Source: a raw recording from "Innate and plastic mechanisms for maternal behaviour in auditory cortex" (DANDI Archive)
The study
The authors image calcium in excitatory or inhibitory neurons of the auditory cortex of female mice while playing tones, pup distress calls and altered calls. They ask how much of the cortex's sensitivity to pup calls is innate and how experience with pups and oxytocin shape it.

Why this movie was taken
It is one of many recordings, made across mice, sounds and stages of co-housing for comparison. Mouse NV28 (C57BL/6) is a pup-naive virgin female at baseline, before co-housing with a mother and litter. Pitch-shifted versions of a pup call were played; sound times are not stored, so no change can be tied to a sound. In vivo two-photon imaging of a calcium indicator (name not recorded) in inhibitory neurons; a cell brightens as its calcium rises with firing. One grey panel, scale not recorded. The clip runs 0 to 58.11 s, 228 frames about 0.26 s apart, from raw frames 285-518 of 980. A centred 7-frame running mean (1.8 s) and 1.3 px smoothing blur brief events; contrast is fixed; fine flicker is photon noise. Neither motion nor bleaching was corrected, so tissue or focus shifts can also change brightness. The excerpt was not chosen for its content and may be uneventful.

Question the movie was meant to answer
Do inhibitory neurons in a pup-naive female's auditory cortex respond to pitch-shifted pup calls, and if so which cells and how?

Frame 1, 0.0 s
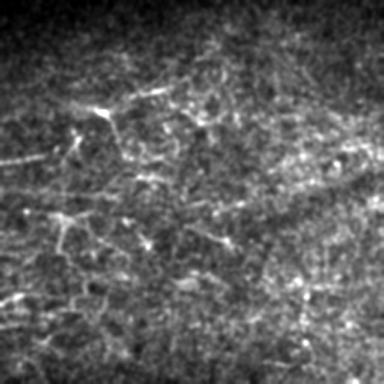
Inhibitory interneurons carry the calcium indicator here, in the auditory cortex of an awake or anaesthetised (not stated) pup-naive female. These GABA-releasing cells are a minority of cortical neurons, and from other work they set the gain, timing and tuning of the excitatory cells around them. When one fires, voltage-gated channels admit calcium and the indicator brightens, decaying over a second or so, so slow brightness stands in for recent spiking. The experiment asks whether pitch-shifted pup calls drive these cells before the female has any maternal experience.

The labelled tissue is mostly neurites. A few cells show a small bright body with tapering branches, such as the multipolar one whose dendrites spread in three directions and another that sends a thin process down from its soma. Long straight segments are probably dendrites or axons crossing the focal plane, and the fine mesh is neuropil. Small dark holes are probably unlabelled somata, mostly excitatory, or capillaries cut across; the broad dark oblique band is probably a blood vessel or its shadow.

One frame cannot separate activity from resting fluorescence: bright cells may simply hold more indicator or lie in better focus. This is therefore only a baseline, with no response yet shown.

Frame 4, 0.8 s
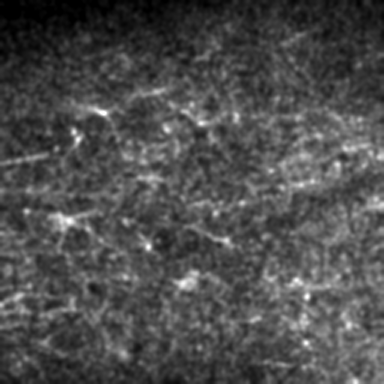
The neuropil dims steadily over these 0.8 s, most clearly in the dense mesh above the dark band. This could be calcium clearing from inhibitory dendrites and axons after shared firing before the clip began, as pumps and exchangers remove it. However, the pattern fits a small shift in tissue depth at least as well. The multipolar cell's soma brightens while its descending dendrite fades, and the process running down from the other bright soma nearly disappears. Meanwhile a short oblique neurite comes into view near the dim edge of the tissue. Thin processes swapping in and out like this probably means that a slightly different plane is being sampled.

The compact, probably somatic structure below the centre of the field also brightens against the general dimming. That may be a real calcium rise in one interneuron, but its outline sharpens too, so focus could explain it. No cell yet shows a convincing response to sound.

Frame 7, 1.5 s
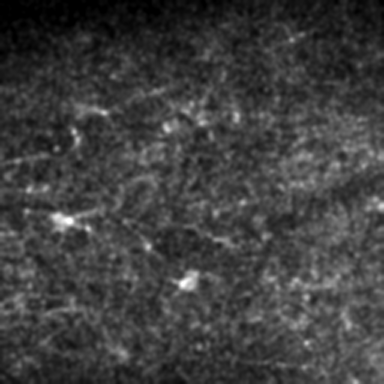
Calcium is probably clearing from the inhibitory dendrites and axons, because the mesh keeps dimming in place and hardly anything brightens: since 0.0 s close to nine tenths of the tissue has dimmed and about 1% has brightened, with no sideways shift. The short horizontal process left of centre fades, leaving a thin curved neurite arching around a darker, probably unlabelled soma. Two neighbouring dark holes above the compact soma merge into one wider area, and neurites bordering the dark band fade too. Labelled neurites losing signal between the holes could join them, so this does not require a new plane.

The multipolar and compact somata brighten progressively, by roughly 8% and 19% since 0.0 s, while their surroundings dim. Firing in these two interneurons could do this, since spikes load the soma with calcium. But the multipolar cell's descending dendrite is lost as its soma fills out, which also fits a plane moving closer to the middle of the cell body. Clearance and a small depth change may both be happening. A later rise and decay with steady outlines would favour activity.

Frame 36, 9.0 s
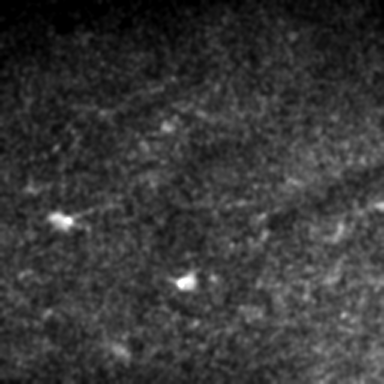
The inhibitory neuropil brightens as a whole and then fades. It is dimmest near 2.4 s, fills with bright, beaded neurites on both sides of the dark band by 4.1 to 5.1 s, and falls mostly between 6 and 7.5 s. A shared bout of interneuron firing, followed by calcium clearance, could produce this, perhaps driven by sound or arousal: during the rise about three quarters of the tissue brightens and under 3% dims, and neurites seen at 1.5 s, such as the one at the left margin and those flanking the unlabelled area, light up again in the same places. A plane rocking back to the same depth could do so too.

The elongated profile above the multipolar cell brightens near 7 s, after the mesh has peaked, and then fades. The compact cell dims at 2.8 s, is brightest near 4.9 s and stays bright while the neuropil falls. Sustained firing is possible, but by 8.2 s a small round profile emerges beside it and a short process appears below the band, and the tissue slides slightly sideways just before 9.0 s, so the plane probably changes late in this interval. The multipolar cell likewise keeps its bright soma as its dendrites fade. Neither cell shows a clean rise and decay, so a call response remains unproven.

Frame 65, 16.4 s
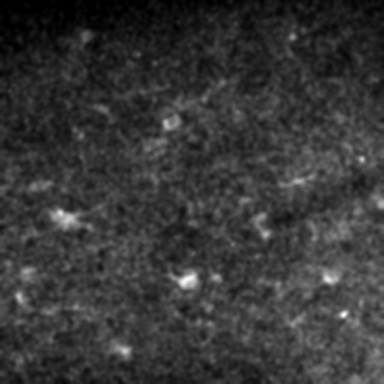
Several interneurons now brighten at different times, which is harder to explain by one shared rise in brightness. The elongated profile above the multipolar cell peaks near 12.0 s and has faded by 13.6 s. A small, probably somatic body near the left margin, below the multipolar cell, appears by 12.3 s, is brightest near 13.8 s, stays bright past 15 s and is faint by 16.4 to 16.9 s, with a second small body just beneath it peaking near 15 s. That rise and fall in a fixed place is a candidate for a spike-driven calcium transient. The compact cell dims, recovers at 12.8 to 13.8 s and declines too, so these cells may share an input, perhaps sound.

The tissue still moves, however, sliding sideways between about 8.5 and 10 s as the multipolar and compact somata dim. A spot in the upper neuropil becomes a ring by 10.2 s, probably a soma whose nucleus excludes indicator, now cut through its middle. A dim body with a short descending process also comes into view at the inner end of the dark band by 11.5 s, and a neurite above the band by 15.1 s. The ring then persists while the left-margin body fades, which modestly favours calcium clearance there, but another sideways slide begins near 16 s, so movement remains possible.

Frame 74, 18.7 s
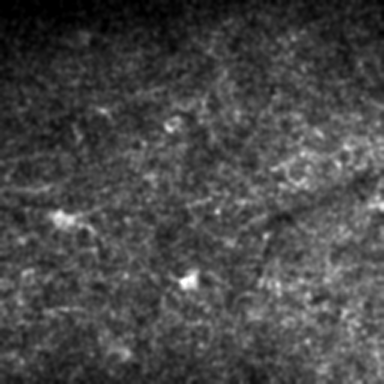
The inhibitory neuropil surges, probably because many interneuron axons and dendrites load with calcium together. The plane changes first: from 16.4 to 17.4 s the tissue slides slightly sideways, and the compact profiles flanking the dark band and the neurite above it fade. The tissue then holds still sideways, and from 17.9 to 18.7 s a bright, beaded mesh fills in on both sides of the band, brightening more than four fifths of the tissue and dimming under 1%. A new depth would normally lose some structures as it gained others, so firing is the likelier cause of this second step. The time-averaging blurs the boundary between the two.

The mesh includes a ring above the band around a dark centre. It may be inhibitory neurites or boutons around an unlabelled, perhaps excitatory, soma, or a labelled soma whose nucleus excludes indicator.

The multipolar cell's descending dendrite reappears while its soma stays bright, as calcium entering the dendrite could do. The compact cell stays bright but gains little beyond its surroundings and loses its side process. No visible soma therefore clearly leads the surge, which may come largely from neurites of cells outside the plane. The left-margin body faded as the slide began, so its earlier fall cannot be read as calcium clearance alone.

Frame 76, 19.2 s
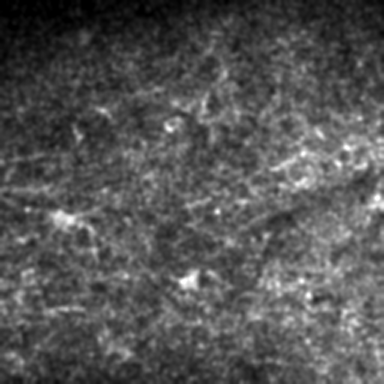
The interneurons' neurites keep gaining brightness in place, as expected if calcium is still rising through the labelled mesh. Three quarters of the tissue brightens further between 18.7 and 19.2 s and almost none dims. The straight neurite beside the ring above the dark band becomes continuous, the multipolar cell's descending dendrite can be followed further, and the short horizontal process low in the tissue and the neurites edging an unlabelled area in the upper neuropil also stand out more. Thin processes that are nearly invisible at rest would emerge this way as their indicator binds calcium, although a slowly settling plane could add to it.

The compact soma does not join the rise, and an arched profile returns beside it. Its own firing therefore seems unchanged while neurites around it brighten.

The ring's lower rim brightens while its dark centre partly fills. Active neurites crossing above or below the centre could do this, as could a plane grazing the edge of a soma or nucleus, so it does not settle whether the cell is labelled.

The profile at the right margin brightens with the mesh and gains a bright spot. Local calcium entry as part of the same surge is plausible, but no separate transient can be claimed.

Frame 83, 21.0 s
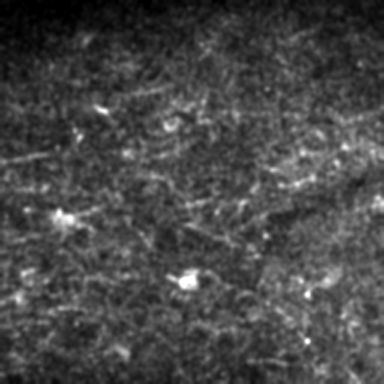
The surge in the inhibitory neuropil peaks near 20.0 s and then subsides, probably as calcium is cleared from the interneurons' axons and dendrites. Above the dark band the mesh has roughly doubled from its level before the surge, and half of that gain is lost by about 21.2 s. The fall covers most of the tissue, with about 2% brightening between 20.0 and 21.0 s. The multipolar cell's descending dendrite and the neurites that edged the unlabelled area in the upper neuropil fade with it, as clearance would predict. A few long, thin neurites stand out as the mesh empties around them; this may be contrast, or a slightly different depth.

The ring above the band dissolves, but its lower rim persists as a straight, beaded neurite. That part was therefore probably a passing dendrite or axon rather than cytoplasm around a nucleus, though the rest of the ring remains unidentified.

The compact soma brightens against the falling neuropil, so it follows the mesh rather than rising with it, and a pale, probably somatic body emerges below the band. Both could be firing, but the compact cell's short process sharpens with its soma, so better focus could contribute. Neither change is a clear calcium transient yet; a later decay with steady outlines would be needed.

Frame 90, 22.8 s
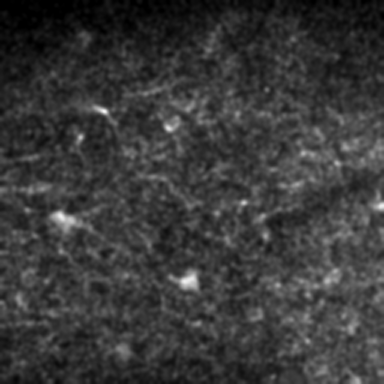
The compact interneuron now dims, which could be calcium clearing after firing, but the plane around it changes again, so this is not the decay with steady outlines I wanted. Its soma stays bright until about 22.0 s and then fades, still holding its square outline and short process. The oblique neurite above it and the arched profile beside it largely vanish earlier, between 21.5 and 22.0 s. A soma spans more depth than a thin neurite, so a moving plane could lose the neurites first and the cell body later.

Other interneuron processes come into view as these go: the bright short profile in the upper neuropil gains a thin, curved extension, and the multipolar cell's lower process can be followed further while its soma dims. Firing would not readily produce that exchange. The pale body below the band fades into patches, weakening my reading of it as a soma. The right-margin profile grows more compact and bright, but one such change cannot establish a call response.

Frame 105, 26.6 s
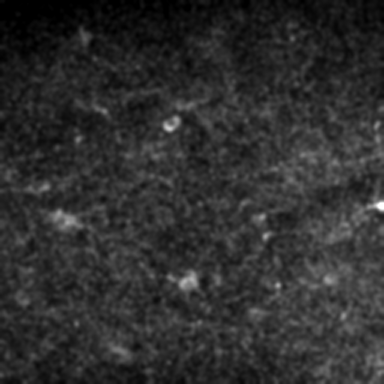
The two large interneuron somata dim together while neighbouring profiles brighten, so changing depth still explains more than a shared fall in firing. The mesh and the long neurite in mid-field are lost mostly by 24.1 s, and the multipolar cell's dendrites fade as its soma turns patchy. The compact cell keeps its position and short process as it dims, closer to the decay with steady outlines I wanted. Calcium clearance may contribute, but a faint profile emerging beside it by 26.1 s argues against a fixed plane.

The small ring in the upper neuropil sharpens and brightens instead. That fits a labelled soma with a nucleus that excludes indicator, cut closer to its middle, though a calcium rise is possible.

The right-margin profile weakens until about 24.6 s, then becomes brighter than before, with a process leading into the tissue. Because other cells barely move sideways, it probably did not simply slide into view; firing or depth could each brighten it, and no call response can be assigned.

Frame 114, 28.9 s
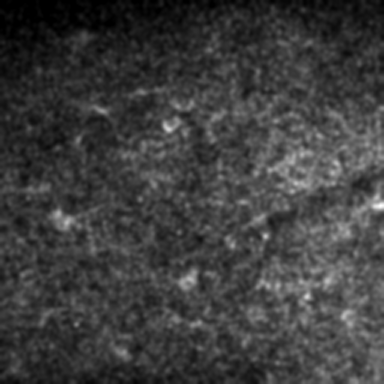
The inhibitory neuropil surges again on both sides of the dark band, probably from a new wave of calcium in interneuron axons and dendrites, while the visible somata do not lead it. Little changes until about 28.2 s; the mesh then fills in quickly and is about halfway up its rise at 28.9 s, becoming beaded and ring-like above the band. Two thirds of the tissue brightens in those 0.7 s, about 1% dims and nothing slides sideways. The last surge reached the same stage about 10 s earlier, so a timed drive such as the sound series is possible, though sound times are not stored.

Some structures do change shape. The small ring in the upper neuropil opens into a cup, and the neurite above it is replaced by a curved profile, so a small tilt or shift of the plane may accompany the surge. Active neurites crossing the ring could also alter its rim.

The multipolar cell's soma becomes smaller while a thin side process and part of its descending dendrite reappear. The compact cell looks fainter against the mesh and loses its short process, so its earlier dimming still cannot be read as calcium clearance alone. The right-margin profile stays bright until about 28.2 s, then weakens slightly and gains an upward branch, which suggests a dendrite-bearing interneuron.

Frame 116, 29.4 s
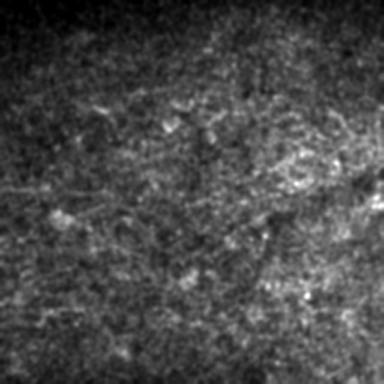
The inhibitory neuropil keeps brightening above the dark band, and it recruits many of the same neurites as the surge about 10 s earlier. The ring-like mesh there gains contrast around its dark centre, much as it did near 18.7 to 19.2 s, and the short horizontal process low in the tissue lengthens again. Two thirds of the tissue brightens further and under 1% dims, while the field stays still sideways, so a second shared calcium rise is likelier than a change of depth alone. Surges in other recordings with these pitch-shifted calls, including two other mice, fall on the same 10.2 s schedule counted from the start of each recording, which points to the sound series as the drive. A thin, straight process extending inward from the left margin above the multipolar cell is newly visible, so the depth may not be identical.

The interneuron somata still do not join clearly. The multipolar soma looks fuller but hardly brighter as its descending dendrite becomes harder to trace, the compact soma gains nothing beyond its surroundings, and the cup-shaped profile loses contrast as its hollow fills. The right-margin profile resolves into two bright spots, much as it gained a spot during the last surge, so its processes may share the input.

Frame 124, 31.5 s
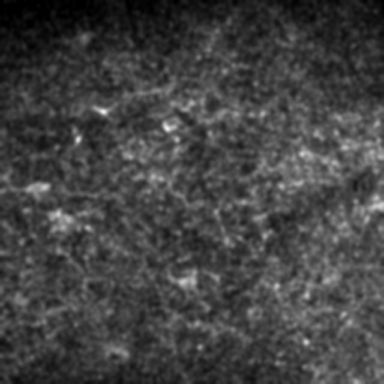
The surge in the inhibitory neuropil peaks near 30.2 s and half of it is gone by about 31.3 s, much as after the peak at 20.0 s, so calcium clearance from the interneurons' neurites probably explains most of the fall. Other structures appear as the mesh goes: the small ring in the upper neuropil reopens around its dark centre, a long neurite returns above it, the compact soma regains its short process and arched neighbour, and a thin process emerges in mid-field, while the short horizontal one low in the tissue fades. About a tenth of the tissue brightens during the fall, so a modest change of depth probably contributes.

A body near the left margin, just above the multipolar cell, brightens by 31.2 to 31.5 s on the straight process already visible at 29.4 s. It is the elongated profile that peaked near 12.0 s, and it is probably a soma with neurites on both sides. It rises while the surrounding mesh falls, so it is not simply collecting neuropil light; firing that lags the surge could do this, as could the change of depth. The multipolar soma turns patchier rather than joining it, so no shared somatic response is evident.

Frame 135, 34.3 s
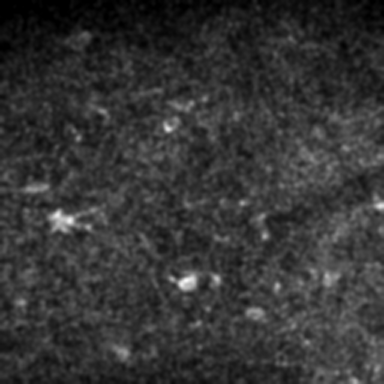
The two large interneuron somata brighten together while the neuropil dims, probably because the plane is moving back toward the middle of their cell bodies. The mesh above the dark band fades gradually, with its loops still traceable at 33.8 s but mostly lost by 34.3 s. From about 33.3 s the multipolar soma fills out and regains two side processes, and the compact soma becomes rounder and much brighter. Shared firing could load both with calcium, but a round profile also sharpens beside the compact cell and a smooth oval body, probably a soma, emerges below it by 33.8 s. Bright somata, dim neuropil and that round neighbour also occurred together at 9.0 s, which favours a return to a similar depth.

The left-margin body thins and fades as the multipolar cell brightens, so the interneurons do not rise as one. Calcium clearance may contribute there, but its changed profile fits a cut nearer its edge. The small ring persists, so the shift may be uneven across the tissue.

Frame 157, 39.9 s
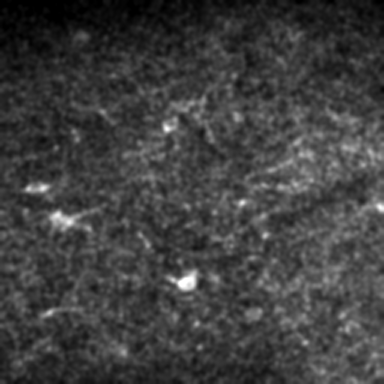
Three interneuron somata brighten together late in this interval, the nearest yet to a shared somatic calcium rise, and they do so when another surge is due, 10 s after the last. The multipolar, compact and left-margin cells are dimmest around 37.1 to 38.1 s, then all recover by 39.9 s in unchanged positions, gaining roughly a third to a half. The inhibitory mesh rises only weakly with them, unlike the twofold surges that peaked at 20.0 and 30.2 s. A common excitatory drive, from sound or arousal, could do this, with different cells recruited each time. However, a long neurite above the dark band and a curved process low in the tissue sharpen at the same time while about an eighth of the tissue dims, so a new depth probably contributes.

The smooth oval body below the compact cell brightens until about 36.1 s and fades by 38.1 s, keeping its place and roughly its outline. Calcium entry and clearance in one interneuron fits that course. But the round profile beside the compact cell also fades, and both belong to the depth seen at 34.3 s, so leaving that depth explains the loss as well. The small ring persists throughout, which again suggests an uneven shift.

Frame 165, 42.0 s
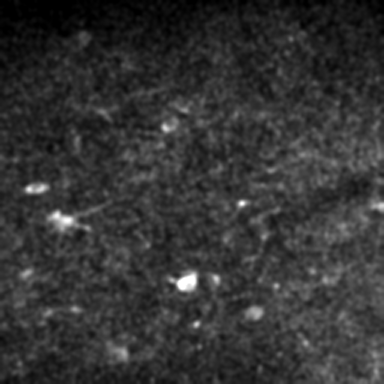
The inhibitory mesh peaks near 40.4 s and has lost half its gain by 41.5 s, at about the pace of the falls after 20.0 and 30.2 s, so calcium clearance from the neurites probably contributes. The interneuron somata outlast it: the multipolar and compact cells are still bright at 42.0 s, so their firing may continue. Depth changes as well. The long neurite above the dark band disappears, fastest after 41.2 s, and the round profile beside the compact cell and the smooth oval body below it return together by 41.7 s, as they did at 34.3 s. Their repeated pairing strengthens a depth explanation for the oval body's earlier rise and fall.

The left-margin body now shows a bright rim around a darker centre, which fits a labelled soma cut through a nucleus that excludes indicator. Better-centred cuts would also keep the somata bright.

A small spot near the inner end of the dark band brightens from about 39.4 s together with the somata, is brightest at 41.0 to 41.5 s and is already falling at 42.0 s. Local calcium entry into a neurite, shared with the same drive, is possible, but the plane is not steady enough to prove a transient.

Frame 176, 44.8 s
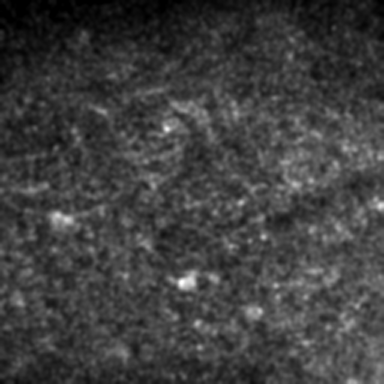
The three interneuron somata that brightened together by 39.9 s now dim together, mostly between 42.0 and 43.5 s, before the neuropil fills in at 44.3 to 44.8 s. Calcium clearance after shared firing fits that early, common fall. However, the left-margin soma does not simply dim: its closed rim opens and becomes a streak on the straight process seen at 29.4 s, probably as the plane leaves its middle for its edge. The compact soma briefly shows a darker centre near 43.0 s, probably its nucleus, and a thin neurite comes into view between it and the multipolar cell, then fades. Depth therefore probably contributes much of the fall, with some clearance possible.

The oval body stays bright to about 43.8 s while the round profile beside the compact cell fades, so their pairing is looser than I argued at 42.0 s. The spot near the dark band also decays by 43.0 s, as a local transient could, but it partly returns with the new mesh and remains ambiguous.

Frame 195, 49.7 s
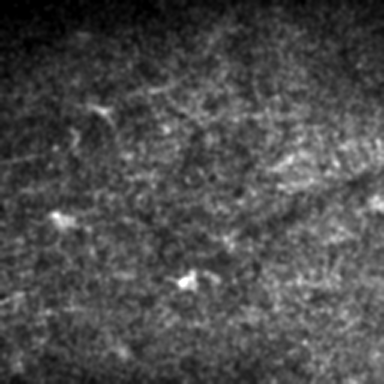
The inhibitory neuropil dims and then surges again, while interneuron somata and dendrites follow a different course. The mesh fades between about 47 and 48.7 s. During that fall the multipolar cell extends several clear dendrites, becoming star-shaped by 48.1 s, and the profile in the upper neuropil regains the curved extension first seen at 22.8 s. Calcium clearance could dim the mesh, but would not reveal these dendrites, so the plane has probably moved through a dendrite-rich depth.

Most of the mesh then brightens between 48.9 and 49.7 s, when the next surge on a 10 s schedule is due, as the multipolar cell's dendrites become harder to trace. An oblique neurite above the dark band brightens where a straight one stood out at 19.2 s, so some of the same neurites are probably recruited. A synchronous calcium rise in inhibitory axons and dendrites, probably timed by the sound series, fits this. The tissue also slides slightly sideways from about 49 s, so depth may add to it.

The compact soma stays bright throughout, without a clear transient. The oval body below it fades gradually and is lost by about 48.1 s; clearance or departure from its depth could explain that.

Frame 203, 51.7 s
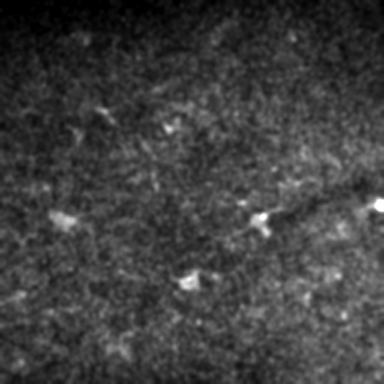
An inhibitory interneuron at the inner end of the dark band brightens abruptly, with a soma, a stout descending process and a thinner one along the band. Its dim outline stood in the same place between 11.5 and 16.4 s, so the cell was there before and now probably fires. It is lost in the mesh at 49.4 s, about 2.3 times brighter by 50.4 s, brighter again by 50.9 s and then nearly steady. Soma and descending process rise together, as calcium entering one cell would make them, and the rise coincides with the surge of the neuropil, which peaks near 50.4 s. A shared drive, probably the sound series, could recruit both.

Depth may contribute, because the tissue slides slightly sideways around 50 s, the multipolar and compact somata dim by 50.4 s and the small cup-shaped profile re-emerges.

The mesh then loses half its gain by about 51.2 s while this cell stays bright, so its signal is not spilled neuropil light. The compact soma recovers. The right-margin profile keeps brightening to its strongest yet near 51.5 s, also outlasting the mesh; it and the cell by the band could share excitatory drive, or better-centred cuts could brighten both. This is the most convincing rise in a single cell so far, but a decay with steady neighbours is still needed.

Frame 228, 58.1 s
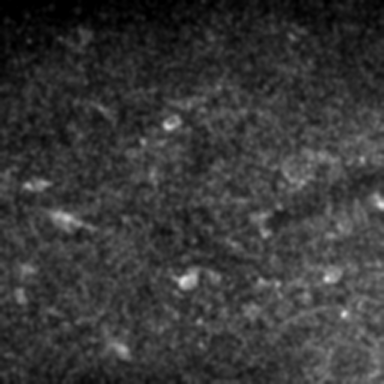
The interneuron at the inner end of the dark band probably rises twice before its calcium clears. It dims near 52.5 s, is nearly as bright again at 53.5 to 54.0 s, and falls to a faint outline mostly between 54.5 and 56.1 s. At 54.0 s the field most resembles that of 13 to 15 s, when the same outline had only about half the contrast, so depth alone does not explain its brightness. Two bouts of firing fit, though a wobble of the plane near 52.5 s could make the dip. The spot beside it brightens again near 53 s. The right-margin profile drops by 53.8 s without a second rise, which weakens a shared drive.

The small body near the left margin below the multipolar cell, the one that was bright from 12.8 s, brightens by 54.8 s, peaks around 56 s and is faint by 57.1 s without moving. It returns with a familiar depth, but peaks after the closest match, so firing remains possible. The multipolar soma becomes spindle-shaped and the compact cell regains its arched neighbour, so the plane is not steady. By 58.1 s the elongated left-margin soma and the ring above the band return.

Mesh surges peaking near 20.0, 30.2, 40.4 and 50.4 s suggest a neuropil response to the sound series, but no visible soma rose clearly above its surroundings at all four.

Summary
Inhibitory interneurons load calcium when they spike, and the indicator reports it in their somata and neurites. Their GABA release is known from other work to shape the gain, timing and tuning of auditory cortex. Here the labelled axons and dendrites surged as a mesh about every 10 s, peaking near 20.0, 30.2, 40.4 and 50.4 s. The clip also opens on a falling mesh, but a rise due near 10 s was barely visible. At 20.0 and 30.2 s the mesh above the dark band roughly doubled, almost all the tissue brightened, about 1% or less dimmed, and the field barely moved sideways, so shared calcium entry is likelier than a change of depth; half the gain was lost in a little over 1 s. Weaker rises near 5, 15, 46 and 56 s fell between these times. Somata mostly did not follow the mesh. The multipolar, compact and left-margin somata rose together around 40 s and dimmed by 43.5 s. A cell at the inner end of the dark band, dimly visible earlier, rose about 2.3-fold near 50.4 s, dipped, rose again near 54 s and faded by 56.1 s. Depth also changed, with sideways slides near 9, 17 and 50 to 54 s, so many single-cell changes remain ambiguous.

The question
The movie suggests, but does not prove, that these interneurons respond. Sound times are missing, yet surges recur every 10.2 s on the same schedule, counted from the start of recording, in another recording of this mouse and in two other pup-naive mice hearing pitch-shifted calls. A recording with tones lacks this rhythm, and this mouse's later recording with tempo-altered calls shows it weakly. The likeliest drive is the sound series. The clearest responder is the inhibitory neuropil, together with a short profile in the upper neuropil that brightened at 20, 30 and 50 s. The three somata at 40 s and the cell by the dark band at 50.4 s rose at surge times but not at every one, perhaps because pitches differed. Sounds can also evoke small stereotyped body movements (PMC9905016), including brief whisking with subtle whole-body twitches (PMC13326863), and shifts in depth can mimic synaptic activity (PMC7318612), so arousal or movement timed by the sounds is not excluded. Which pitch drives which cell cannot be read here. Motion-corrected traces aligned to the sounds over many trials are needed.

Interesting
1. The mesh doubled at 20.0 and 30.2 s while the compact soma gained little beyond its surroundings. Axons and dendrites of interneurons outside the plane may carry much of the response. Confidence is moderate. Indicator confined to somata, or imaging several depths at once, would test it.

2. The cell by the dark band had about twice the contrast at 54 s that it had at 13 to 15 s, when the field looked most alike. It was probably firing rather than simply better centred, and its two peaks could be two bouts. Confidence is moderate, because depth was matched only from the picture. A calcium-independent second fluorophore, with pupil and movement records, would separate the causes.

3. The small ring-shaped cell often keeps a dark centre, whereas the compact soma usually looks filled. Indicator may have entered the compact cell's nucleus; in other work nuclear build-up of GCaMP accompanies disturbed calcium signalling (PMC5904127). The indicator here is not named, and confidence is low, since its centre darkened briefly near 43.0 s. A z-stack with a nuclear stain would test this.

